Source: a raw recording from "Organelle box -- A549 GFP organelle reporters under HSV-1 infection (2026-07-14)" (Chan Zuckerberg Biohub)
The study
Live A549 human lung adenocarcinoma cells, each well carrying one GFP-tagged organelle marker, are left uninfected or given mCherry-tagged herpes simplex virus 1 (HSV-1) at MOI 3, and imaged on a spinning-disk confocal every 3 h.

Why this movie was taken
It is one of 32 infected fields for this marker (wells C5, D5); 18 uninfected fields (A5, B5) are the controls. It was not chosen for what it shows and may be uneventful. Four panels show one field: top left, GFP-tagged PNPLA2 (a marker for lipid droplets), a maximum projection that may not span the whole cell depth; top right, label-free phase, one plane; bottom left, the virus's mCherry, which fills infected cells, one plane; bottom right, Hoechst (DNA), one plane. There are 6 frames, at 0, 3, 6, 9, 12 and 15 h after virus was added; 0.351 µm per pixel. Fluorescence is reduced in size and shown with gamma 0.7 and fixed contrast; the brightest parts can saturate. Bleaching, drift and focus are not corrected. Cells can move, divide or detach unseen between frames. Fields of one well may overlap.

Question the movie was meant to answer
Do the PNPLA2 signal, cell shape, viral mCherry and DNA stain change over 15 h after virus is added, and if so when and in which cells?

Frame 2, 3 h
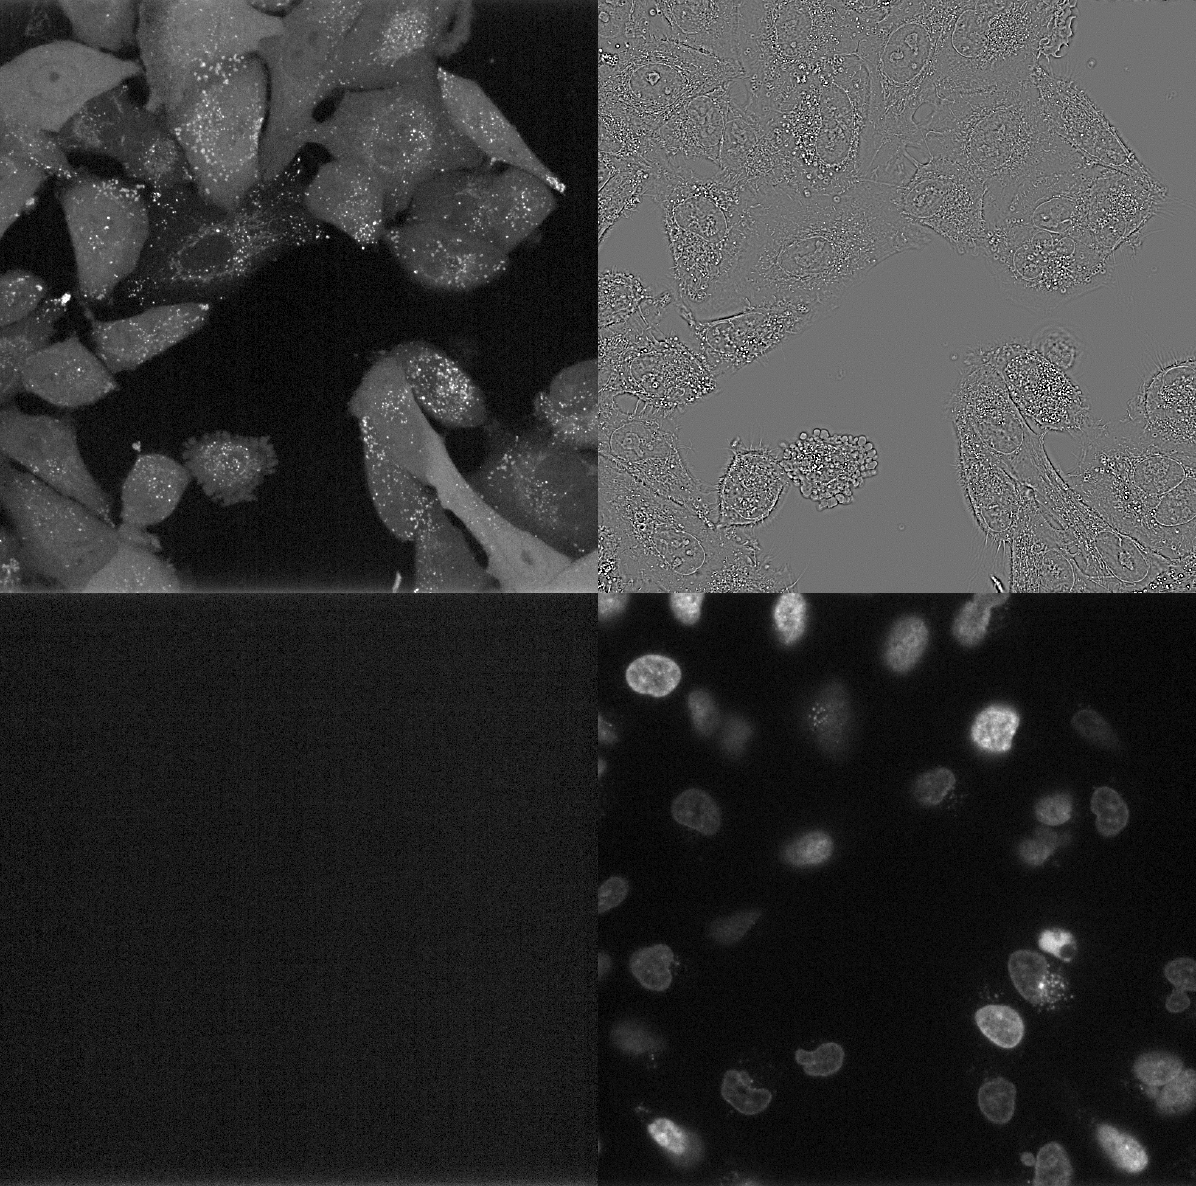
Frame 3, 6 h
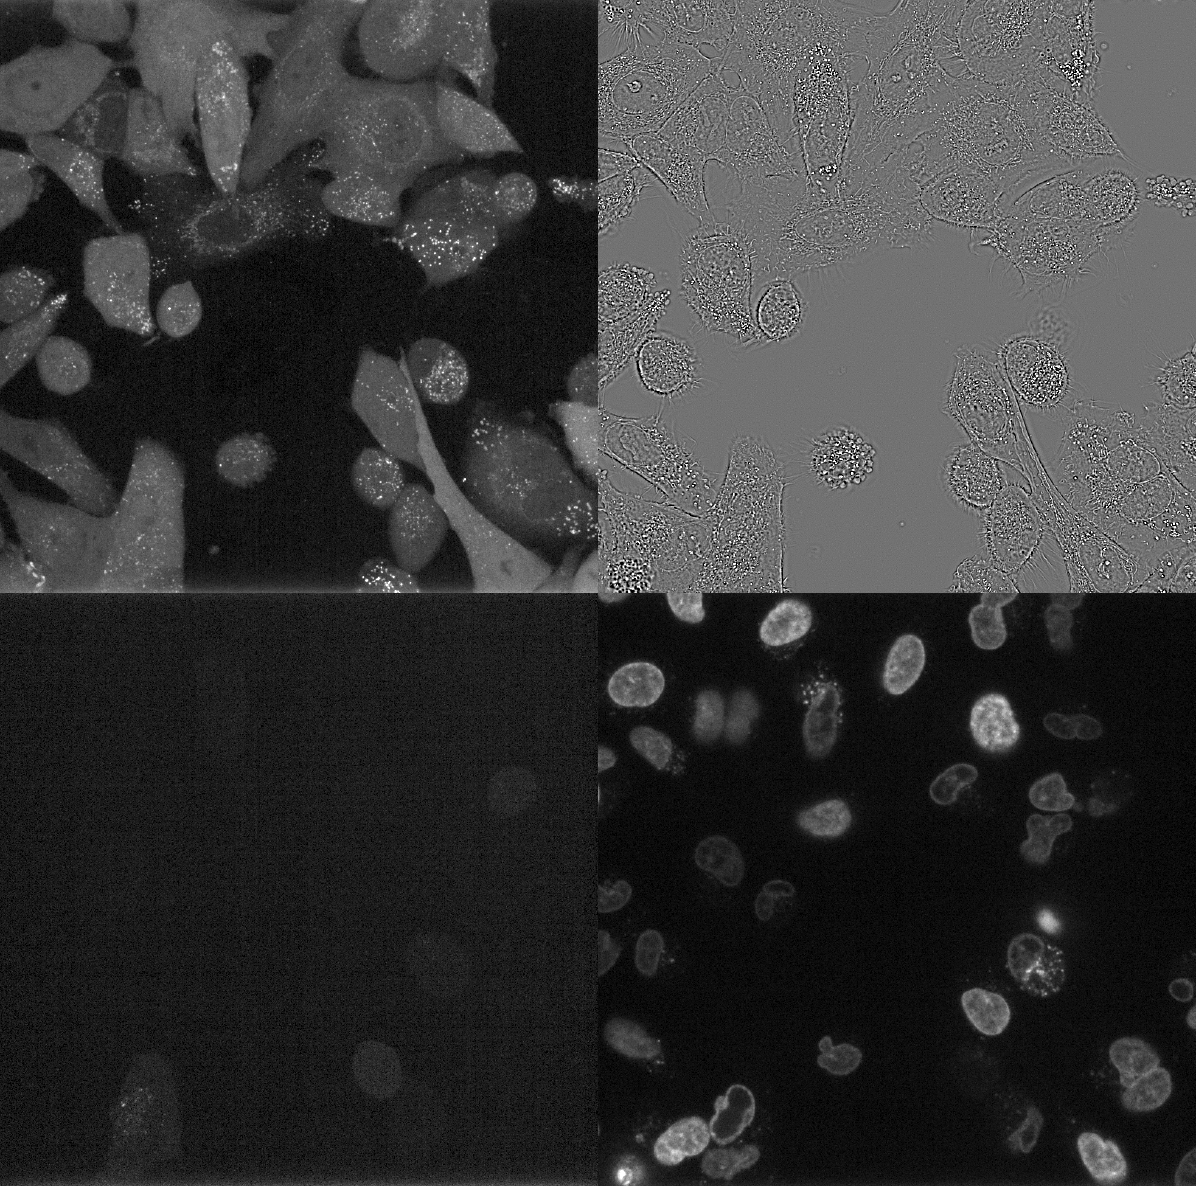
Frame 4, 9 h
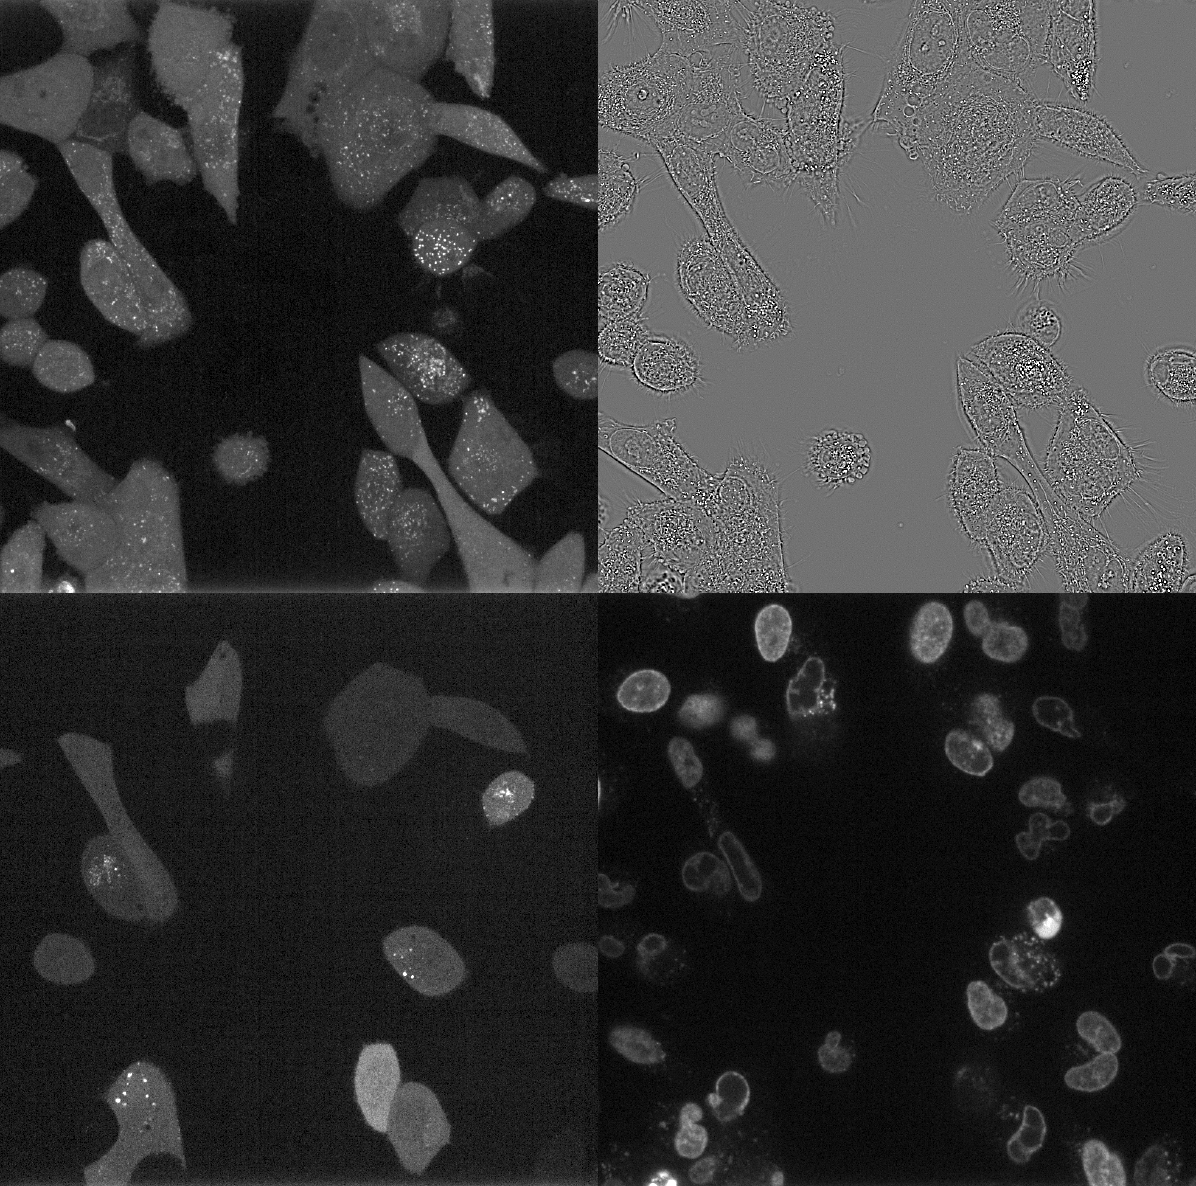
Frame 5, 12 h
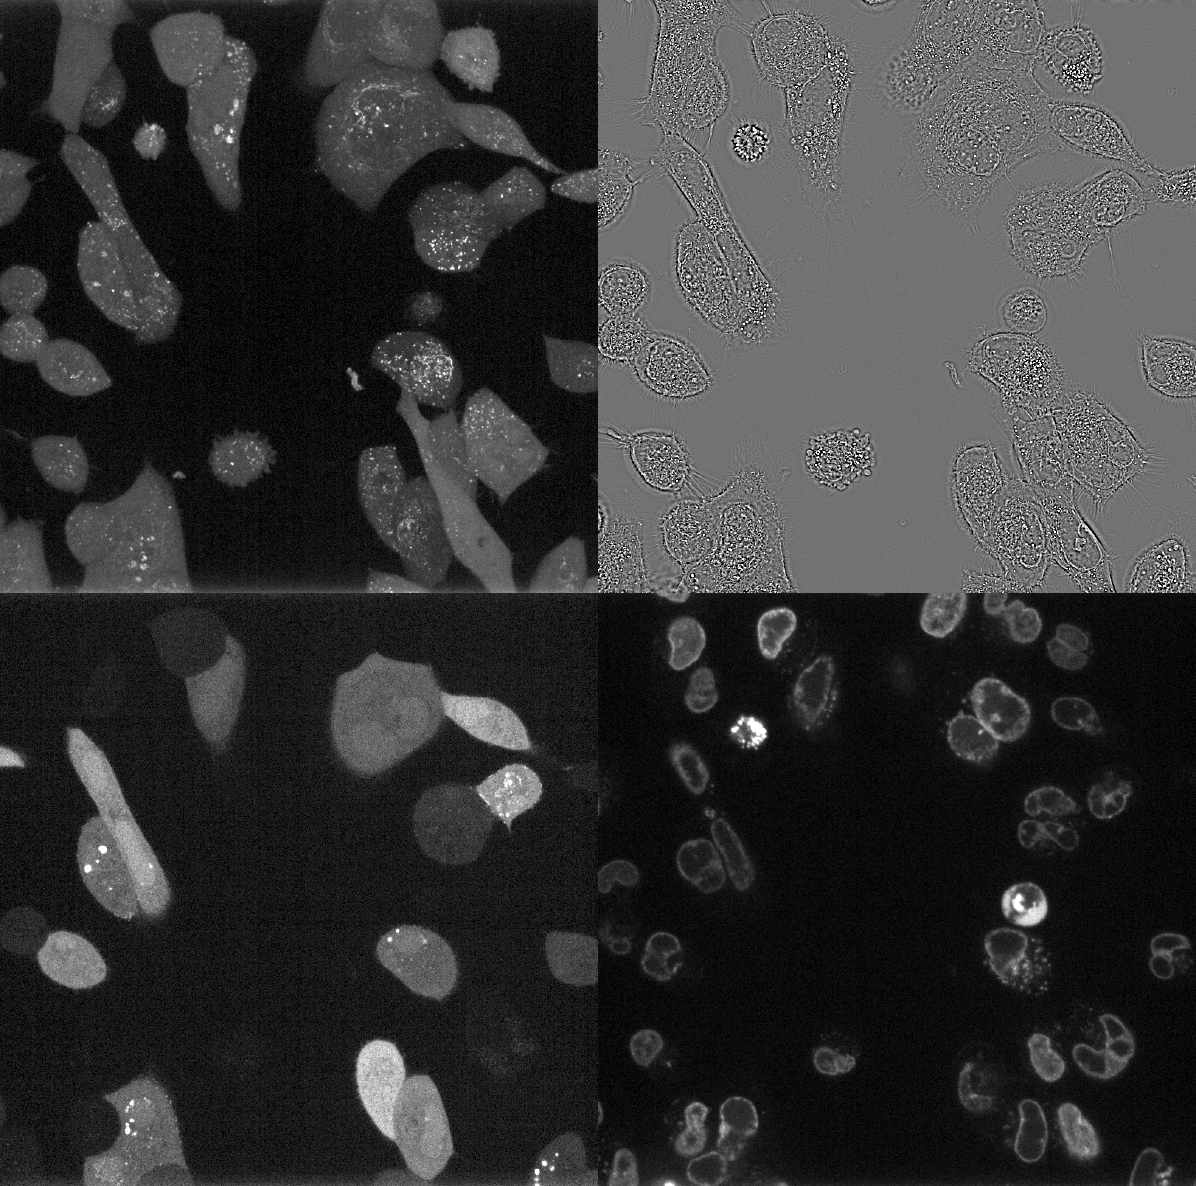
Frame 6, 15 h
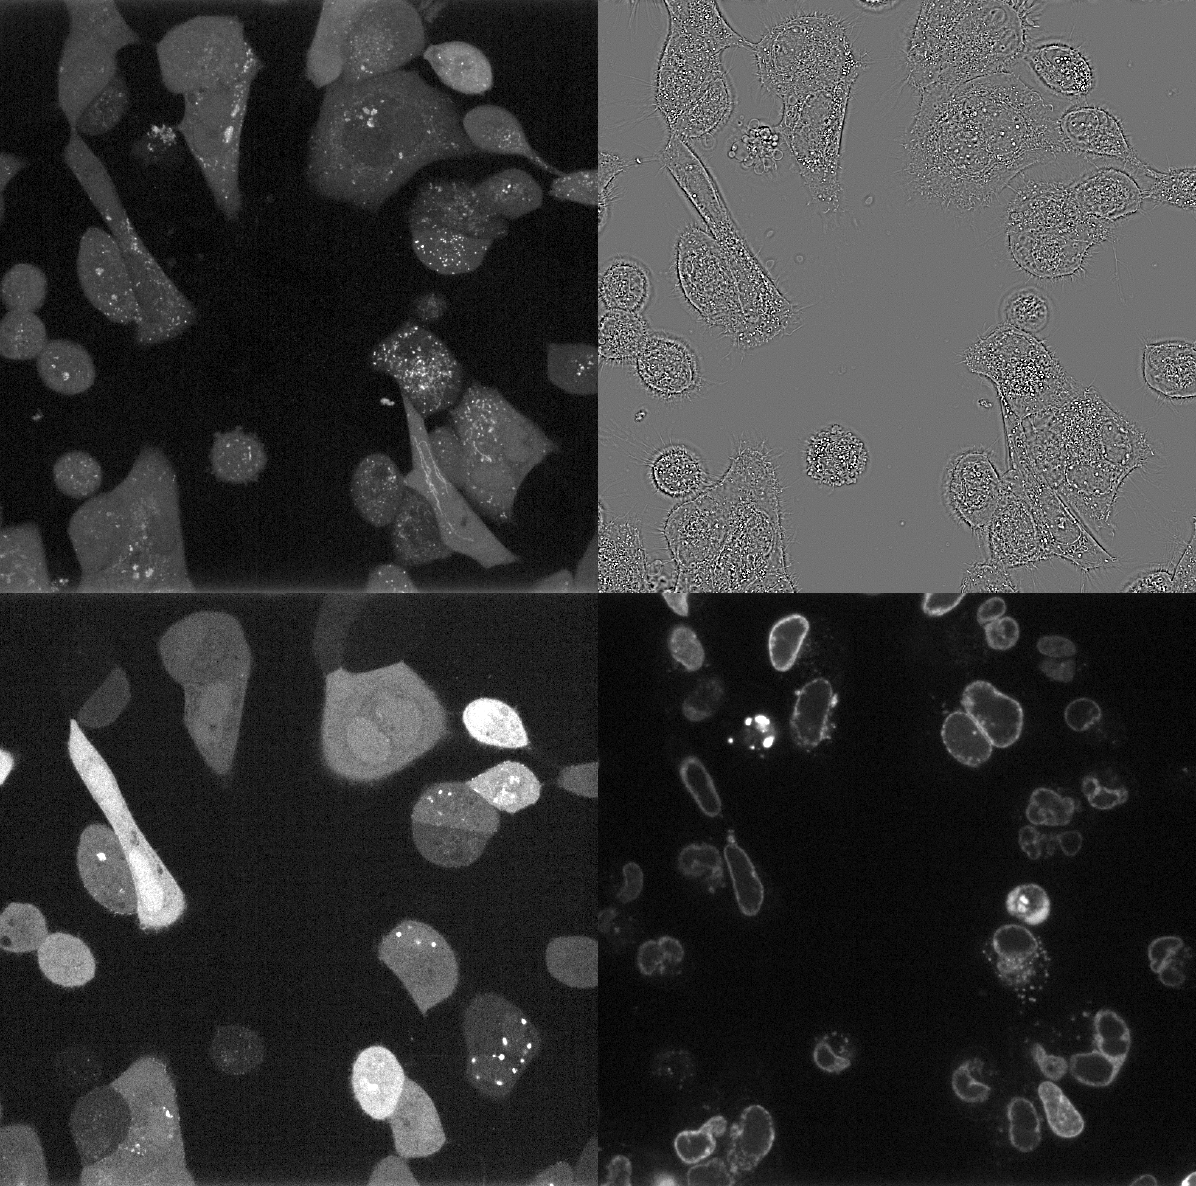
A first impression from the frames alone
Nuclei hollow out before the viral reporter is clearly visible. Seen: the two Hoechst profiles are filled at 9 h and rimmed and hollow at 12 h, while mCherry is barely detectable; mCherry is clear only at 15 h. At 6 h some rimmed nuclei also lie in cells without visible mCherry. Established: growing HSV-1 replication compartments push host chromatin outward. Inference: nuclear takeover may run ahead of reporter build-up in some cells, so the reporter would undercount infected cells. A detection limit or a single-plane section could produce the same order.

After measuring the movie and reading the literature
A few infected nuclei hollow before viral glow
In six tracked herpes-infected cells the nucleus already looked hollow in the DNA stain one 3-hour frame before the virus's red reporter was clear, but in the cell first pointed out both appeared in the same frame, and most cells showed no such lead that could be measured.

What cannot be tested here comes first: there is no replication-compartment stain, no inhibitor, no finer time step and no named reporter construct. The cause of the order is therefore inferred. The cell the first reader singled out also fails to show a lead.

As HSV-1 replicates, its compartments push host DNA to the nuclear edge, turning a filled Hoechst disc into a ring. In the named cell the two lobes are filled at 9 h and ringed at 12 h. Nuclear mCherry is at background at 9 h, 50 units at 12 h and 370 at 15 h, where control noise has SD 2.3. Reporter and ring thus appear in the same frame; only brightness lags.

The side remark holds in a narrower form. At 6 h, 12 of 96 scored nuclei in four infected fields were hollow without clear mCherry, against 5 of 181 in those fields at 0-3 h and 1 of 346 in two uninfected fields. Nine of the 12 look hollow by eye. Six of these could be linked automatically to 9 h, and all six were then mCherry-positive; two further linked nuclei, filled by eye, stayed negative. Overall 6 of 8 scored hollow nuclei converted against 12 of 48 filled ones (P=0.010, uncorrected). The other three hollow nuclei moved too far for certain identity.

Several measurements cut against a general rule. Two of the six already carried faint mCherry. With a stricter mCherry cut the excess at 6 h is 7/96 against 4/181, P=0.053. Only 7 of 42 linked conversions between 3 and 12 h scored hollow beforehand, although the score misses some rimmed nuclei. One nucleus was clearly mCherry-positive while still filled, perhaps through shared cytoplasm.

Both channels are single planes, so projection did not create rims, but a section can mimic or hide them, and faint mCherry can be lost in scaling and noise.

The simplest reading is ordinary compartment growth with a reporter that becomes visible late. Its nuclear enrichment and puncta suggest, but do not show, a late capsid-type fusion. Live Hoechst rim formation from about 4 hpi is known (PMC6832731), as is the lag of late mCherry-VP26 behind early expression (PMC10901367). What remains new is only the per-cell order in six A549 cells, with a practical caution: mCherry alone may miss some infected cells at 6 h in these fields.

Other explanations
1) Detection limit alone: the viral protein is present but below noise. Shown for the named cell (display only) and likely for 2 of 6 tracked nuclei; cannot be excluded for the other 4. About 0.5; overlaps with the main account.
2) Single-plane section or focus making false rims: explains the 3 of 12 false positives and probably the 5 of 181 at 0-3 h (not viewed one by one apart from later ones). Against it for the six: the same section type gives 1 of 346 in controls, and the tracked nuclei remain rimmed or distorted at 9 h. Focus was not matched between wells. About 0.1.
3) No fixed order, only cell-to-cell variation: 12 of 18 linked 6-9 h conversions were scored filled beforehand, although a 3 h gap can hide hollowing. One nucleus (main, x 92, y 178) had mCherry about 275 at 9 h while filled and rimmed only at 12 h; its elongated body also holds a rimmed nucleus, so cytoplasm sharing or fusion may have brought mCherry in (inference). About 0.35 that the order varies among cells; compatible with the main account.
4) Dying nuclei: the six are not condensed and their cells persist at 9 h. About 0.03.

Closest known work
Nearest: PMC6832731 (opened, passages): live Vero cells, Hoechst and EYFP-ICP4 virus, foci at 2 hpi, larger compartments about 4 hpi with chromatin moved to the rim. Same: live Hoechst rim formation. Differs: ICP4 is seen before rims; 5-10 min steps; Vero and B cells.
PMC10901367 (opened, passages): IE-promoter YFP plus late mCherry-VP26; neurons at 100 PFU per drop, YFP 3.3 +/- 1.7 hpi, mCherry 9.4 +/- 2.5 hpi; only 55.7% of YFP-positive cells became mCherry-positive by 16 hpi. Same: a late mCherry lags infection. Differs: no nuclear rim score; our construct unknown.
PMC7948757 (opened, passages): eYFP-ICP0/gC-mCherry staging at MOI 3. Differs: no rim-versus-reporter order in the passages read.
PMC5671993 (opened, passages): CMV-driven mCherry-NLS, onset differing by more than 3 h between cells. Differs: early-type reporter, no rim score in the passages read.
PMC3432071 (opened, passages): tagged VP26 can aggregate in nuclei; a lead for the puncta only.
PMC5378911, PMC5473834: openings only.
Left as new: only the per-cell order of Hoechst rim and this reporter in six A549 cells.

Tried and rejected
First segmentation failed to save; the second used a stripe-affected mCherry background and was replaced by a control-derived template, so control mCherry is not independent of the background correction. Cuts were chosen after looking, so a sweep was run: the 6 h excess over 0-3 h weakens with stricter mCherry cuts or ratio >=1.6. An earlier '9 of 9 become positive' was cut to 6 tracked nuclei after wider crops, and '0 of 285' controls is 1 of 346 when 18 h is included. 'Positive but filled' counts were not used as proof that mCherry leads, because many of those nuclei look rimmed but are poorly segmented. Processing: Hoechst and mCherry are single planes, not projections or averages, so projection cannot make the rims, but one plane can mimic or miss them. Grey levels were linearised; 8-bit scaling, downsizing and clipping (about 1-2% of mCherry pixels at zero) can hide faint signal. The 3 h sampling limits the lead to an interval, not a duration. Only 4 of 32 infected and 2 of 18 control fields measured. Searches found no direct rim-versus-reporter comparison in titles or openings; not exhaustive.

